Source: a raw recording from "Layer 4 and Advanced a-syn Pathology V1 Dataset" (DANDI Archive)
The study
The authors injected alpha-synuclein preformed fibrils, which seed Lewy-like aggregates, into mouse primary visual cortex (V1) and imaged neuronal calcium in vivo, in layer 4 at 3-6 months after injection and in another mouse line at a later stage.

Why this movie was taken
It is one of many such runs, not chosen for its content, and may be uneventful. Live Scnn1a-Cre:GCaMP8s mouse 1999, 5 months after injection; whether it got fibrils or was a control is not stated. The run is labelled DG, read as drifting gratings; stimulus times are not stored. Two-photon imaging of GCaMP8s, mainly in layer 4 excitatory neurons; it brightens when they fire and does not label aggregates. Left: fluorescence, fixed contrast. Right: same field, dF/F against each pixel's 30th percentile in this clip, 0% (black) to +86% (white); speckle is noise, embossed edges are tissue motion. 150 frames, 0-59.6 s, 0.4 s each (four raw 10 Hz frames averaged), an excerpt of a 1500-frame run. Frames were rigidly aligned and smoothed; bleaching was not corrected. Scale not recorded; the view may be rotated or mirrored.

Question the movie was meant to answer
During a visual stimulation run, which cells in this V1 field change in fluorescence, when, and are the changes shared or separate?

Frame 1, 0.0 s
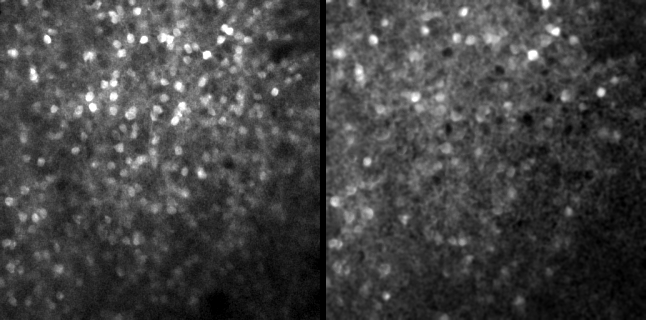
The field is a sheet of mouse V1 in which mainly layer 4 excitatory neurons carry GCaMP8s, so each bright round soma is a cell whose indicator level and calcium together set its fluorescence. In V1 generally, these neurons receive thalamic drive from the eye and excite one another locally. Spikes open voltage-gated calcium channels, calcium binds the sensor, and the soma brightens quickly, then fades over some hundreds of milliseconds or longer as calcium is cleared. Gratings should recruit cells according to orientation and position, while running or arousal can shift many cells together. The run probes whether these neurons act separately or jointly, in a cortex that may or may not contain seeded alpha-synuclein.

At the outset the population is already active, unevenly: a scattered minority of somata stand well above their own baselines in dF/F, with quiet or only weakly raised neighbours between them. The surrounding neuropil, the mesh of dendrites and axons, is also modestly raised, probably reflecting shared input, although uncorrected bleaching would also lift the earliest frames. A few dark, cell-sized spots are probably neurons at or below baseline within that raised mesh. The dimmer lower corner yields little signal, so silence there cannot be inferred.

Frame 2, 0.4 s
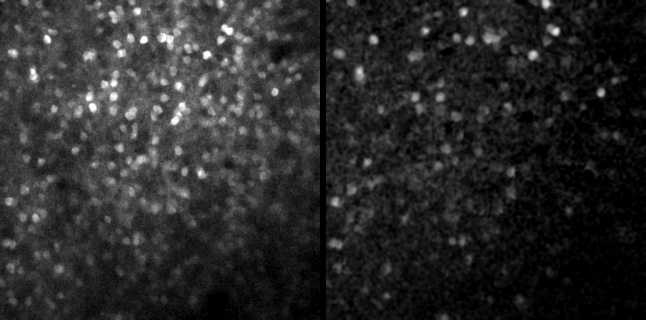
The network is coming down from a shared active state. Across the field the neuropil falls back close to baseline within 0.4 s, while a scattered minority of layer 4 somata stay raised and now stand out singly. The likeliest reading is that a common volley of thalamic and local input to the dendrites and axons has ended, and calcium is being cleared. The somata decline unevenly: several bright ones dim clearly, whereas others, including an elongated pair near one edge, hold much of their signal, probably through continued firing or larger calcium loads.

The earlier suggestion of bleaching now looks weak, since the drop is too fast for gradual bleaching. A settling of the illumination at the start could contribute, but it should have lifted the dark somata too. Those spots are less conspicuous now mainly because the mesh around them fell. Slight tissue movement may also contribute, given the crescent edges on some cells at the outset. No stimulus link can be drawn.

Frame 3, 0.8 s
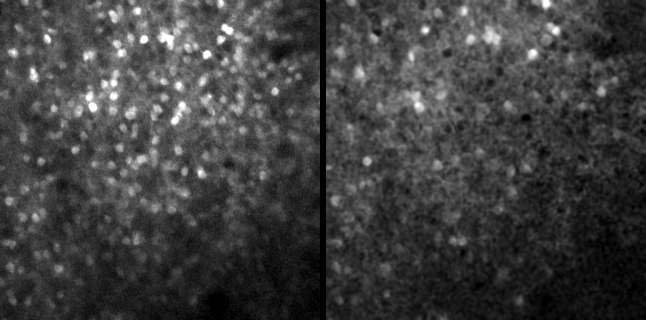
The shared signal returns. Calcium rises again through much of the neuropil within 0.4 s, most strongly in the better-lit upper and central tissue, probably because another volley of thalamic and local input has reached the dendrites and axons. The layer 4 somata do not simply follow it. One member of a close pair brightens and the cluster near the top edge stays high. Several cells that stood out a moment ago are lost in the raised mesh, but almost none of them falls in raw fluorescence: the mesh has mostly risen to meet them, so they need not have stopped firing.

Dark, soma-sized gaps reappear, as expected if quiet cell bodies sit within active neuropil; most of these cells brighten less than the mesh around them. A uniform change in illumination should lift both alike, so the start-up settling suggested earlier is unlikely to be the whole explanation. Shared input and individual spiking are therefore partly separable here. Whether this rise and fall follows gratings or arousal cannot be told.

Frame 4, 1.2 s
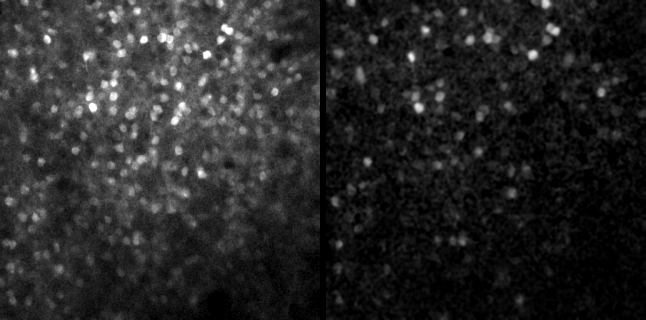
The neuropil signal collapses again within 0.4 s, leaving a sparse set of raised layer 4 somata on a nearly baseline mesh. Such a fall is within reach of calcium clearance once input stops: in mouse brain jGCaMP8s loses half its signal in about 200 ms (PMC10060165). One narrow cell in the upper left, which had brightened with the mesh, now keeps its signal without it, and a thin process, probably a dendrite, shows elevated signal beside it, consistent with spikes raising calcium in both soma and neurite. The bright cell in the nearby cluster stays high too, so its activity or remaining calcium outlasts the shared signal.

Several somata hidden at 0.8 s stand out again, including one near the top edge. They have not fallen silent and refired: the top-edge cell's own fluorescence hardly changes, and it is the mesh around it that has gone. Smeared, ring-like edges show that the tissue also shifts slightly, perhaps from running, which distorts cell outlines. At least one soma remains dark throughout, so it is probably below its own baseline.

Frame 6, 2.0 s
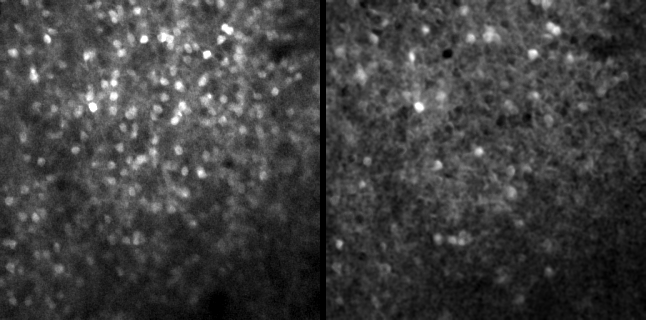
The neuropil signal surges again, after staying low and fading further through 1.6 s, so this third rise is abrupt and the intervals are uneven. A shared burst of thalamic and local input, perhaps accompanied by arousal, could drive calcium into the dendrites and axons together. Shaded edges on several cells show slight tissue displacement, but essentially no soma loses fluorescence, as some should if the plane had simply shifted to other cells.

The layer 4 somata diverge as the mesh rises. The brightest member of the upper-left cluster, which had been fading slightly, jumps to a higher level, and two cells in the central field brighten more than the mesh, probably from new spiking. The narrow cell with the process and the cluster neighbours brighten too, but by less than the mesh, so they stand out less without having gone quiet. The persistently dark soma stands out sharply because the mesh has risen by about a quarter around it while it gained only about 8%, which marks it as a quiet cell. No grating response can be assigned.

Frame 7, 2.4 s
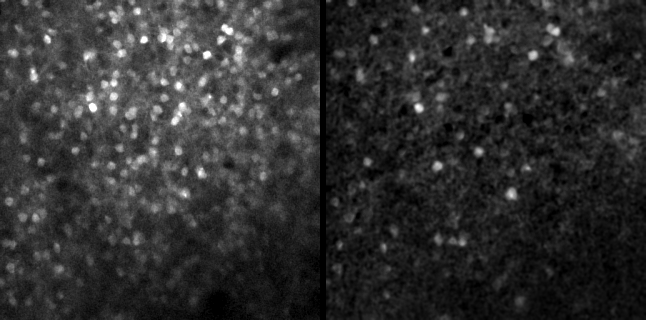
The shared neuropil signal collapses for a third time within 0.4 s, while many layer 4 somata keep theirs. The brightest upper-left cell dims only slightly, and the two central cells stay raised as the mesh around them goes dark. Their spiking or leftover calcium therefore outlasts the shared event, which supports somatic activity partly separate from the mesh. A cell lower in the central field, already rising at 2.0 s, brightens further against this fall, in raw fluorescence as well as dF/F, so it has probably fired.

This mesh drop, about a tenth of the raw signal, is not too fast for GCaMP8s to report real calcium clearance after input ends, given a half-decay of about 200 ms in mouse brain (PMC10060165). Cell outlines change slightly with it: one central soma goes from a crescent to a full disc, so a small displacement accompanies the fall. The persistently dark soma keeps its own fluorescence as the mesh drops; its outline only becomes less distinct because its surroundings darken, so it still reads as a cell below its usual level.

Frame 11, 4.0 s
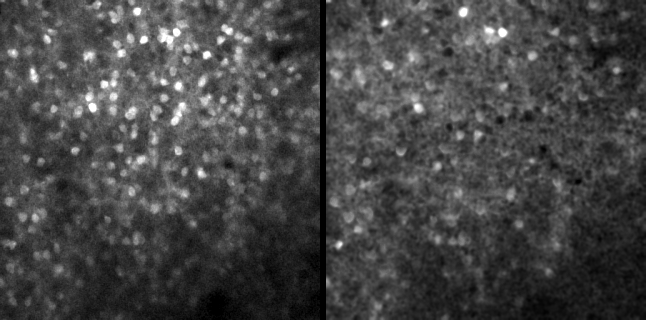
The layer 4 network builds a shared rise in stages this time, with individual cells taking turns on top of it. The neuropil stays low through 2.8 s, lifts at 3.2 s and climbs further by 4.0 s. Growing thalamic and local input or arousal could load the dendrites and axons with calcium in this stepwise way, more gradually than the earlier one-step surges. Crescent-edged somata show slight displacement, but the tissue hardly moves sideways while the mesh climbs, so movement is a poor explanation of the climb.

One central cell fires by 2.8 s and peaks at 3.2 s together with its neighbour and the lower central cell; all three then decay over the next 0.8 s or so, a pace that fits calcium clearance after spiking slows. Near the top edge, one soma brightens progressively, while another appears beside an already active cell at 3.6 s and strengthens in raw fluorescence too, so both are probably newly recruited. The brightest upper-left cell stays active throughout. Somatic activity is therefore staggered rather than simply following the mesh, though no grating can be assigned to it.

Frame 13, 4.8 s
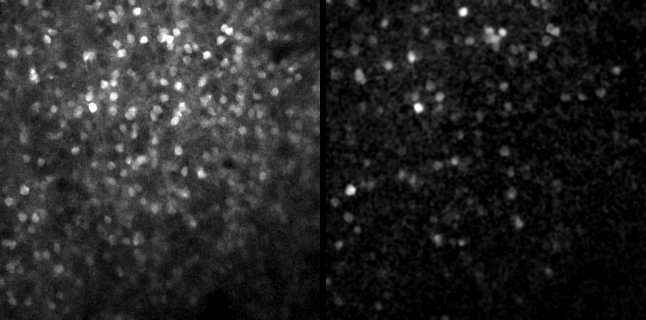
A new group of layer 4 neurons is recruited while the shared signal is still high, and its activity outlasts that signal. By 4.4 s a soma near the left edge brightens from almost nothing, in raw fluorescence too, so it has very probably just fired. The elongated pair, the narrow upper-left cell and another member of the cluster near the top edge also strengthen. A thin process again shows beside the narrow cell, supporting a link between spiking and dendritic calcium.

The neuropil then falls to baseline by 4.8 s. The left-edge soma and the brightest upper-left cell stay high, while the cluster dims, probably clearing calcium. A crescent-edged cell fades at 4.4 s, before the mesh drops, so displacement and mesh signal are not locked together; shared input becomes more plausible, though a focus shift remains possible. The dark somata vanish now because the mesh is equally black, not because they have recovered. The coincident onsets could reflect a grating or arousal, which cannot be distinguished.

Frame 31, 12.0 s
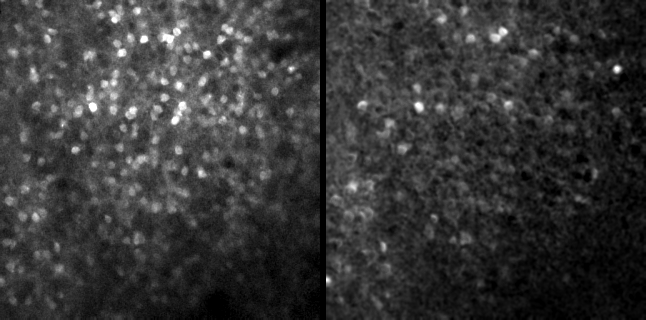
The layer 4 activity of 4.8 s dies down, and after a spell of tissue movement a smaller, partly different set of cells is active by 12.0 s. The left-edge soma loses most of its signal by 6.0 s and the brightest upper-left cell dims too, consistent with calcium clearance after spiking slows. At 7.2 s nearly every soma has a bright and a dark side, so the tissue itself has shifted, perhaps because the mouse ran or adjusted posture.

The mesh then falls, rises and falls again at 8.4, 9.6 and 10.8 s. Displaced edges accompany the rise but also the dark mesh at 10.8 s, so displacement does not set the mesh level, which favours shared input. From 11.2 to 12.0 s the mesh is up again, by about 17% on the left but 7% on the right, a regional difference that suits a neural source better than a uniform change of brightness.

By 12.0 s the upper-left cell and top-edge cluster are bright again, and a cell near the right edge stands out, in raw fluorescence too; these have probably fired anew. Crescent-shaped cells near the left edge may only have moved. No grating can be assigned.

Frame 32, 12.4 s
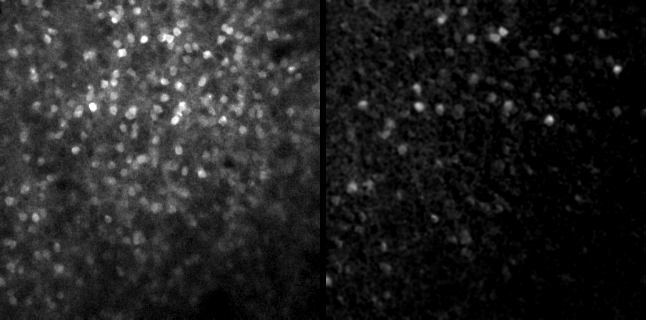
One layer 4 neuron reaches its peak on its own as the shared signal collapses. A soma right of centre, starting to brighten but barely distinguishable from the mesh at 12.0 s, becomes one of the brightest in dF/F and also gains a further 17% in raw fluorescence, while the mesh around it goes almost black. Spiking with rapid calcium entry is the likeliest cause, because falling mesh signal should not light up one cell. The right-edge cell fades over the same 0.4 s, probably clearing calcium after its recent burst, so the two cells are out of step.

The brightest upper-left cell dims but, like the top-edge pair, stays well above the mesh, consistent with continued firing or leftover calcium. Several faint crescents near the left edge sink with the mesh, so their apparent signal was mostly displacement or mesh rather than firing. The tissue hardly moves sideways between these frames, so settling is unlikely to explain the mesh drop; a real fall in shared input followed by calcium clearance is simpler.

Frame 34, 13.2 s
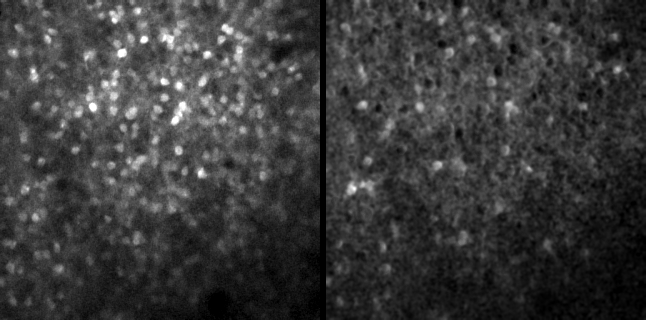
The layer 4 neuron that lit up at 12.4 s falls back by 12.8 s while the mesh sinks further, then holds its level as the shared signal surges at 13.2 s and merges into it. An isolated rise and fast partial decay fit a short burst of spikes followed by calcium clearance. The right-edge cell keeps nearly the same fluorescence from 12.4 to 13.2 s; it only looks weaker now because the mesh has risen around it.

The surge arrives in one 0.4 s step. A left-side pair brightens strongly with it and a soma below centre newly stands out, and both rise more than the mesh, so they were probably recruited by a common volley of input or arousal. One cell near the upper left edge, one above centre and one toward the upper right also gain about a third or more in raw fluorescence, although the bright mesh half hides them. Dark somata appear at the same moment, but no cell loses fluorescence; the dark ones simply rise less than the mesh. Quiet cells within driven neuropil explain that without a change of depth. The brightest upper-left cell persists throughout, probably through continued firing or leftover calcium.

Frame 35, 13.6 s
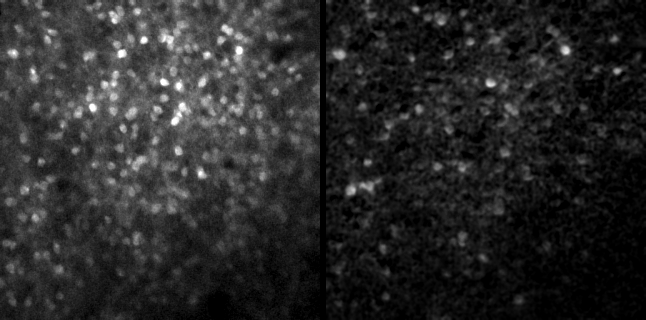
Three widely spaced layer 4 neurons, recruited with the surge of 13.2 s, now emerge and keep strengthening as the shared neuropil signal collapses: one near the upper left edge, one above centre and one toward the upper right. All three had already gained about a third or more in raw fluorescence at 13.2 s, half hidden by the mesh, and they rise further as the mesh darkens. Fresh spiking with rapid calcium entry is the likeliest cause. Because their onsets coincide with the shared event across much of the field, common drive is more likely than chance, though unproven, and their firing outlasts that drive.

The left-side pair stays bright without the surge, and a short extension, perhaps a neurite, shows beside it. Its persistence suggests real firing or leftover calcium. The soma below centre dims slightly, consistent with calcium clearance.

Many sharp dark somata shrink to irregular patches, mainly because the mesh that outlined them has faded, while other cells become crescents, so a small displacement accompanies the change. No grating can be assigned.

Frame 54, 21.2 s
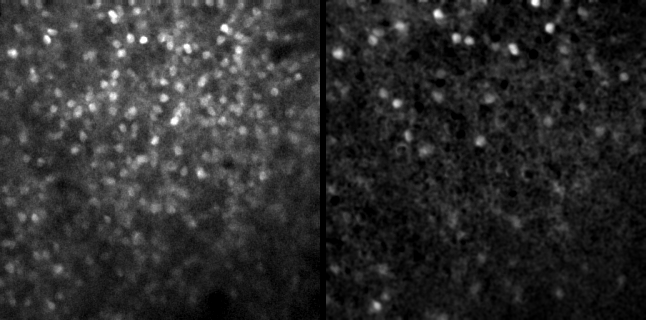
The layer 4 network passes from a very quiet state into a large shared surge, then into a changed set of active cells. At 14.8 s the mesh is nearly black everywhere and two of the three neurons from the 13.2 s event dominate; the left-side pair fades gradually, a pace that fits calcium clearance. All three neurons weaken to a common low near 16.4 s, as the mesh also bottoms out, and brighten together by 17.6 s; the upper-left-edge cell stays the most raised through the dip. This repeated co-variation slightly favours shared drive for them over coincidence.

From 19.2 to 20.4 s neuropil calcium stays strongly raised, by about 20% on the left against about 6% on the right at 20.0 s. So regional a change is hard to produce by a shift of the whole tissue or of the illumination, and several left-sided somata brighten strongly in raw fluorescence too, so real input and spiking are likely, perhaps with arousal. One left-centre soma peaks at 20.0 s and its close neighbour at 20.4 s; as the mesh partly recedes by 21.2 s the first has dimmed sharply, while the neighbour and several top-edge cells are still raised. Recruitment is therefore probably staggered within the shared event. No grating can be assigned.

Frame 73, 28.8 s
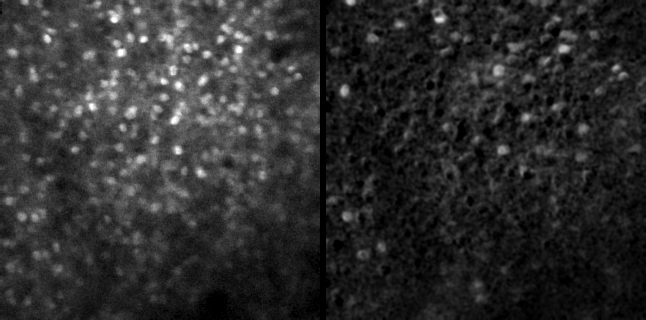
The layer 4 network finishes one shared event, falls nearly silent, then enters another with a largely different set of active cells. Neuropil calcium is raised again at 22.4 s but has collapsed by 23.6 s, and the mesh stays almost black through about 25.6 s. Two central somata stand out during that lull and fade by 26.4 s, consistent with local spiking and calcium clearance without a shared surge. The elongated pair declines over several seconds, while an upper-right cell fires strongly at 22.4 s, falls to about half by 24.4 s and is bright again at 26.4 s.

The mesh climbs from 26.4 to a peak at 28.0 s, perhaps through renewed input or arousal. Sharp dark somata within it mark cells that stay quiet, while the embossed edges by 28.8 s show that the tissue also moves. A soma just below centre gains about half its raw signal in one step at 27.6 s, peaks at 28.0 s and is still raised as the mesh recedes, so it very probably fired. A cell above centre goes from dark to bright by 28.8 s and gains about a third in raw fluorescence over the last 0.4 s, so it has probably fired too. A lower-left cell is active at 22.4 s, nearly quiet at 24.4 s and active again from 26.4 s, bridging both events in two bouts. No grating can be assigned.

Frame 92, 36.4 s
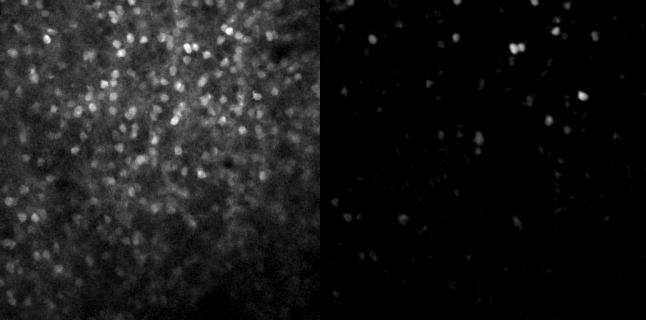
Layer 4 activity begins here with a strong, regional shared event and then passes from cell to cell. At 29.2 s the neuropil surges by about 21% right of centre but only 7% on the left, and a group of somata there and in the central field gain roughly 30-55% in raw fluorescence in one step. As the mesh collapses by 30.0 s these cells stand out and then decline through 32.8 s, consistent with a shared bout of spiking followed by calcium clearance. Its restriction to one part of the field argues for local or position-specific drive rather than whole-tissue motion, although embossed edges show that some movement coincides. The cell above centre peaks at 29.6 s and stays bright through the collapse before fading, which confirms that it fired.

A close pair near the top is recruited in sequence. One member peaks around 31.2 s; its partner is faint until 33.6 s and jumps in raw fluorescence at 34.0 s. Both stay high for seconds, probably through continued firing, perhaps on shared input or mutual excitation.

The mesh rises again at 31.2, 34.0 and 35.6-36.0 s, the last stronger on the left. An upper-right neuron fires during that last rise, peaking at 36.0 s, and is still bright at 36.4 s as the mesh falls nearly silent. No grating can be assigned.

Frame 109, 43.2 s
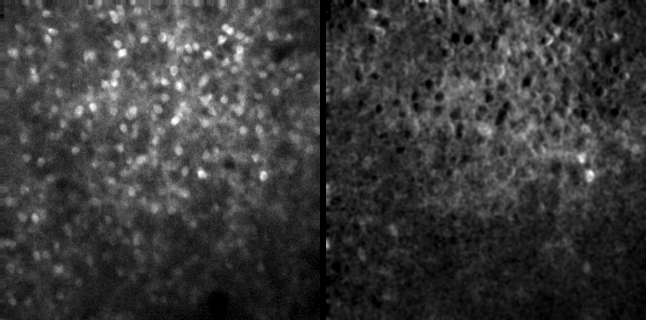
Layer 4 neurons take turns firing over a mostly quiet mesh, then a broad surge sweeps the upper and central field. The upper-right neuron decays by 37.2 s, flares again at 38.0 s and is low by 38.8 s, consistent with two bursts each followed by calcium clearance. The close pair near the top stays raised through 42.0 s, probably through repeated spiking, with one member usually stronger. A lower-left-edge soma builds to a plateau at about 39.2-40.8 s, and another near the upper left edge lights up strongly at 40.8 s, in raw fluorescence too. Both fade by 42.0 s, and by 42.4 s the mesh is black.

By 43.2 s mesh signal has risen by about a third over 0.8 s, most in the upper and central tissue, perhaps from shared input or arousal. Many somata turn dark against it, including recently active ones, yet essentially none loses fluorescence: they gain less than the mesh, as quiet cells in driven neuropil should. The pair had already faded by 42.8 s, before most of the surge. A change of depth is therefore not needed, though slight blurring leaves some movement possible. Two neurons toward the right, below centre, brighten by about half and have very probably fired; a faint process beside the upper one may be a dendrite. Other central cells are also rising within the bright mesh. No grating can be assigned.

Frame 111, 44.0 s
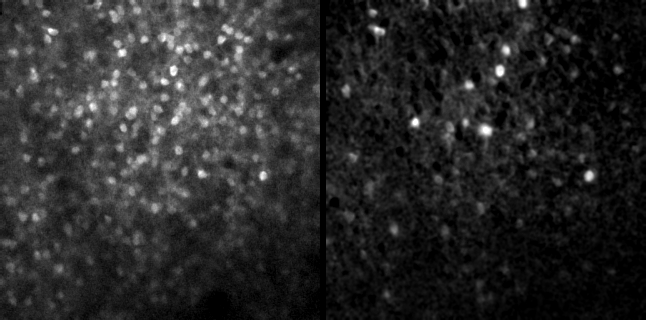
A scattered group of layer 4 neurons, recruited with the surge, emerges as the shared event ends. These cells were already gaining fluorescence faster than the mesh at 43.2 s, and by 43.6 s, while the neuropil is only partly down, one central soma is very bright and another to its left and one at the top edge stand out. Two neurons above centre follow more gradually, reaching nearly full strength by 44.0 s on a much darker mesh; the lower one brightens clearly in raw fluorescence too. Most other somata merely lose the shared part of their signal, so these few have very probably fired. Their clustered, staggered onsets could reflect common drive, local excitation or a grating, which cannot be distinguished.

A faint process beneath the brightest central cell may be a calcium-loaded dendrite. Of the two neurons toward the right, the lower stays bright, while the upper falls over 0.8 s along with its nearby process, a pace that fits a short burst followed by calcium clearance. Dark patches persist where quiet cells sit within the remaining mesh signal, and crescent edges show that some displacement continues.

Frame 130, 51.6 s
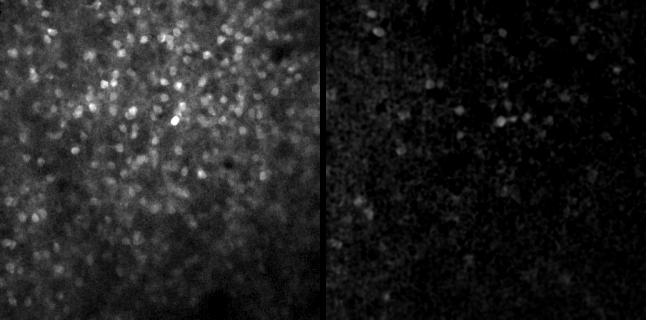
The recruited group falls silent, and the layer 4 network sinks to one of its quietest states before a weak, partly different set of cells returns. The left member has almost gone by 45.2 s and the brightest central cell has dimmed; the two cells above centre and the rightward neuron fade more slowly, to weak signal by 46.4 s. This decay fits calcium clearance after staggered spiking stops. A lower-left cell with a diffuse halo is prominent at 46.4 s but much weaker by 48.0 s, probably a brief burst.

The mesh rises by nearly a fifth at 46.4 s and drops back within 0.4 s; dark somata within it also gain fluorescence, only less, so they mark quiet cells rather than movement. Mesh and somata go almost black at 49.2 s, as deep as the lulls near 37 and 42.4 s. A lull in shared input could explain this; partial recovery by 51.6 s argues against bleaching alone.

The neuron beside the formerly brightest central cell goes from dark at 44.0 s to raised by 44.8 s, in raw fluorescence too, so it has very probably fired. It stays moderately raised and is faint only in the lull, which suggests continued firing, although this cell is so bright that its raw signal reaches the display limit. No grating can be assigned.

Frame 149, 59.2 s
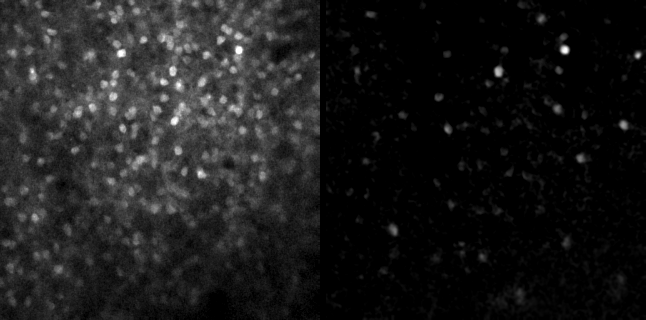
The layer 4 network alternates between near-silence and brief shared surges, then ends with scattered neurons active on a dark mesh. An upper-left-edge neuron peaks at 52.4 s, in raw fluorescence too, and largely fades by 54.0 s, fitting a short burst and calcium clearance. The field falls at 53.2-53.6 s to its deepest lull of the run so far. Neuropil signal then surges at 55.2, 57.6 and 58.8 s, collapsing after each. One neuron left of the upper centre begins to brighten at 54.4 s, before the first of these surges, peaks with it, dims and rises again at 57.6-58.0 s. Its early start makes spiking a better explanation than a change of depth. Dark neighbours during the surges are cells that gain less than the mesh, not cells that dim.

By 59.2 s that neuron is nearly at baseline, while others above centre, toward the upper right, near the right edge and at lower left stand out. The two brightest jump in raw fluorescence at 58.4 s, so they have very probably fired; the one above centre is already declining from its 58.8 s peak.

The central neuron I suspected of sustained firing slips nearly to its dF/F baseline. It only appears constant in raw fluorescence because it sits near the display limit, so raw brightness is a poor guide for this cell. Shared and separate changes coexist, and no grating can be assigned.

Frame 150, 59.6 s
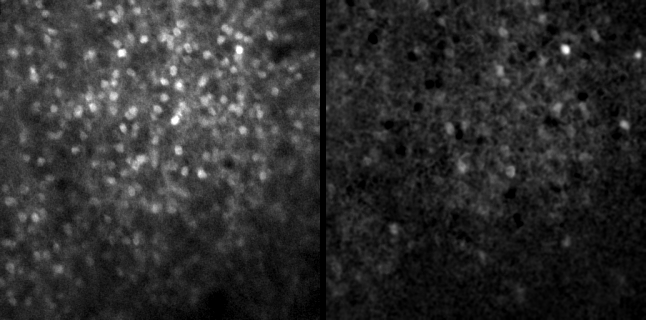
The clip ends as another shared surge begins: neuropil signal rises by about a sixth across most of the field within 0.4 s, strongest in the better-lit central and upper tissue. Thalamic and local input could be loading the dendrites and axons with calcium. Many sharply dark somata appear at once, including a close pair left of centre. They are not dimming: typically they gain about half as much as the mesh, and only their contrast against it has reversed. Quiet cell bodies within driven neuropil fit this better than a shift in depth, which should make some cells lose fluorescence.

The brightest upper-right neuron keeps its signal, and the two near the right edge hold theirs, consistent with continued firing or leftover calcium. The bright neuron above centre continues the decline it began after 58.8 s, as expected for clearance after a short burst. Two somata just below centre rise by about a third or less, more than the mesh, so they are perhaps newly firing; with no later frame, this cannot be confirmed. Separate somatic activity remains better supported than a specific source for the shared component, and no grating can be assigned.

